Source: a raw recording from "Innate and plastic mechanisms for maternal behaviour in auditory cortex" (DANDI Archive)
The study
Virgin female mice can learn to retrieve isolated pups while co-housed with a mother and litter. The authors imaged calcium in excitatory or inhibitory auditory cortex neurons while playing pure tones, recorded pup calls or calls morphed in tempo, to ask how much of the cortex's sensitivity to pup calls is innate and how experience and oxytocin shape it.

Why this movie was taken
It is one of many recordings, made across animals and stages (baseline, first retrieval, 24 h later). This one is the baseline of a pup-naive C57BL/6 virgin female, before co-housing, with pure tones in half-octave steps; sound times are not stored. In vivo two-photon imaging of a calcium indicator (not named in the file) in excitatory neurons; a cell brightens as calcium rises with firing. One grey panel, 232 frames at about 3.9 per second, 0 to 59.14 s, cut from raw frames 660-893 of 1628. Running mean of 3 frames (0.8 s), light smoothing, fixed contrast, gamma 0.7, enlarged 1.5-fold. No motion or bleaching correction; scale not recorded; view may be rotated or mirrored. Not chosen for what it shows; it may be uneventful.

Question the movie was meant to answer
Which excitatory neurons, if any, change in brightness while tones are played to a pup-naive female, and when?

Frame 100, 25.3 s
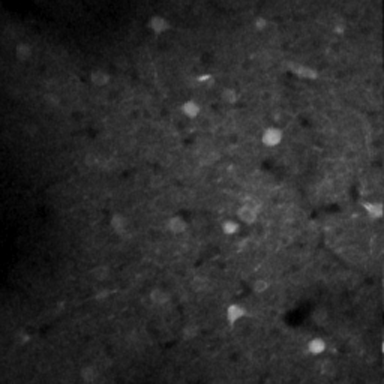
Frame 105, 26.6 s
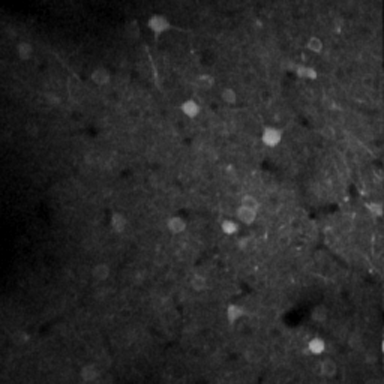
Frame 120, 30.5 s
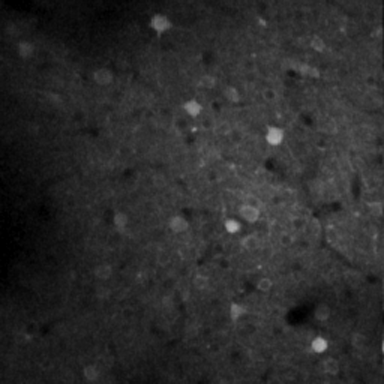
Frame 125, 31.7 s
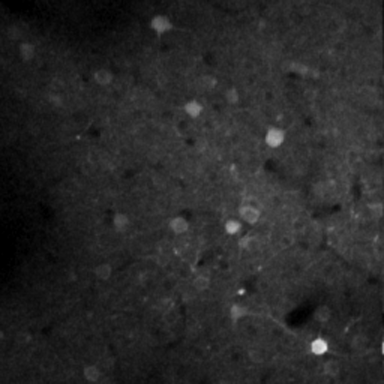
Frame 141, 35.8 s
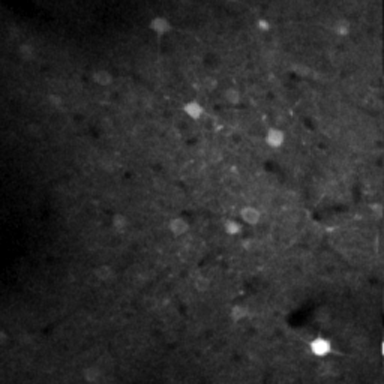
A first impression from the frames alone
Cytoplasm brightens before the nucleus in the filled-looking neurons. Seen: each cell shows a bright rim around a dimmer centre early in a burst (diamond near 20.2 s, round at 31.7-32.0 s, polygonal at 36.6-37.1 s), then looks evenly filled later (23.6, 33.8 and 39.2 s). The round cell is clipped later, so its filling is less certain. The notes put the polygonal change down to drift, but three cells at different times show the same order. Known: spike-driven calcium enters at the membrane and reaches the nucleus late, and indicator in the nucleus can report it. Inference: these cells have nuclear indicator, so their slow somatic decay would partly be nuclear calcium. This would tie the slow fading of the teardrop, diamond and round cells, against the roughly 1 s decay of ring-shaped cells, to one cause.

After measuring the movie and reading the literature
Filled neurons show a bright rim early
At the start of a burst, three bright nerve cells look like a ring round a dim centre and later look evenly filled, and in two of them the centre clearly fades more slowly, which fits the known slow signal of calcium sensor inside the nucleus.

The picture sequence is real. In the diamond, polygonal and round neurons of this naive female, early burst frames show a bright ring round a dim, off-centre disc of nuclear size, and later frames look filled (3 of 3 cells). Among main-movie filled cells, the core/rim ratio dips at bursts more than in quiet periods of the same cell in 15 of 16 events. The notes' drift explanation does not hold, because neighbours do not follow and shifts are small; bursts at frames 126-130 are less clean.

The word 'before' is not established. The core reaches half its rise only 0.05-0.07 s after the rim, well under one 0.26 s frame and no more than two halves of the rim differ from each other; the peak is in the same frame in 12 of 16 events. Frames were averaged over 0.8 s. Averaging treats core and rim alike, so it could not create a ring or a difference in decay, but it hides onset order. A single optical plane mixes out-of-focus cytoplasm into the centre and nucleus into the rim, which blunts differences. The 59 s excerpt limits the number of bursts, and clipping could make the round cell look filled too early.

Slower fading of the centre is well supported in two cells. In diamond and polygon, rim plus a lagged copy of it accounts for 75 and 78% of what a proportional model leaves, a static curve 36 and 18%, a time-reversed lag 1-2%. Half-fall is 4.1 s in core, 2.8 in rim and 1.0 in dendrite for diamond; 1.5, 1.3 and 0.8 s for polygon. It does not generalise cleanly. Nine of 25 filled cells across six movies pass the full criterion, and 1 of 42 unfilled; but a simpler measure, signal kept at 2 s, is higher in the core in 43 of 70 filled and 45 of 78 unfilled events.

My reading is nuclear indicator with slower nuclear signal in diamond and polygon (about 0.75). The step to one cause for all slow cells is weak (about 0.3): rims are slow too, teardrop and top decay alike in core and rim, and the round cell may have kept firing. No nuclear marker or raw frame could be checked, so compartment and mechanism are inference.

The record does not mention it; the paper was not available. The principle is known: faster signals in cytoplasm than nucleus and slow nuclear-filled cells are stated in PMC4846379, with wider, slower transients in PMC9699699; a dye study found no nuclear delay. Ordinary, and useful mainly as a caution.

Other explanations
Same calcium timing, different compartment brightness: early ring simply shows that cytoplasm changes more than nucleus, with no measurable onset lag. Half-rise data (0.05-0.07 s) are compatible, and unfilled ring-shaped cells also dip, some deeply (ring cell 2.00 to 0.58). It explains the ring, not the slower core of diamond and polygon. About 0.15 as a full account of these two.
Extra buffering or slow calcium clearance in over-expressing somata: the rim is slow too (diamond 2.8 s, round 11.5 s), and teardrop and top have nearly equal core and rim decay. Not excluded; about 0.45 as a co-cause of slow fading.
Continued firing: round's dendrites show further bumps until about frame 155, so part of its long plateau is activity.
Dendrite geometry: thin processes clear calcium faster anyway (established knowledge), so fast dendrites do not prove a nuclear cause.
Drift or focus: main-movie dips follow each cell's own bursts and neighbours do not follow; about 0.03, but it may contribute at frames 126-130.
Clipping or static indicator saturation: a static map does worse for diamond and polygon, but better than or equal to the lag for teardrop (0.63 v 0.55), top (0.43 v 0.34), near equal for pyramid (0.40 v 0.42). About 0.05 for the two.

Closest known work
PMC4846379 (opened; nearest): says indicator responses are 'larger and faster in the cytoplasm than in the nucleus (unpublished data)' and that GCaMP6 nuclear-filled cells have slower decay, citing Tian 2009 and Chen 2013. Same claim; the passages read give no within-cell in vivo traces. Left as new: only burst-by-burst core and rim values in two cells of one recording.
PMC9699699 (opened): in vivo nucleus-filled GCaMP6m neurons have wider transients and slower on/off rates. Compares cells, not compartments, in the passages read.
PMC5904127 (opened): GCaMP accumulates in nuclei with time and expression. Context.
PMC1950097 (opened): with Fluo-4 in cultured hippocampal neurons nuclear and cytoplasmic transients were virtually synchronous, no measurable envelope delay. Counter-evidence to a long diffusion delay.
PMC8387235 (opened): maternal-behaviour study, AAV1 Syn-GCaMP6s in auditory cortex for photometry; does not show which indicator was used here. PMC3777791 could not be opened.

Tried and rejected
Controls run: monotone static map, time-reversed lag, swapped roles, split rim, neighbours at the same frames, quiet-time null, event-wise half-rise and 2 s retention.
Measurements against my reading: no onset lag above a frame; 2 s retention alike in filled and unfilled cells; median retention negative in rec_15981093 (-0.05, positive in 5 of 13), the movie with the clearest rings; 16 of 25 filled cells fail the slow-core fit; round cell's split-rim control is high (0.62) and its static map fits well (0.76); cell at 228,230 favours the reversed copy (0.13 v 0.05); one rec_15980756 cell too (0.46 v 0.24); another in rec_15980614 has split rim 0.75.
Dropped: automatic rest core/rim classes of a check (baseline near zero in quiet cells), off-centre ring masks of a check, polygon dendrite after its early fall (drifts below baseline). A check was a failed script. Searches ran out.

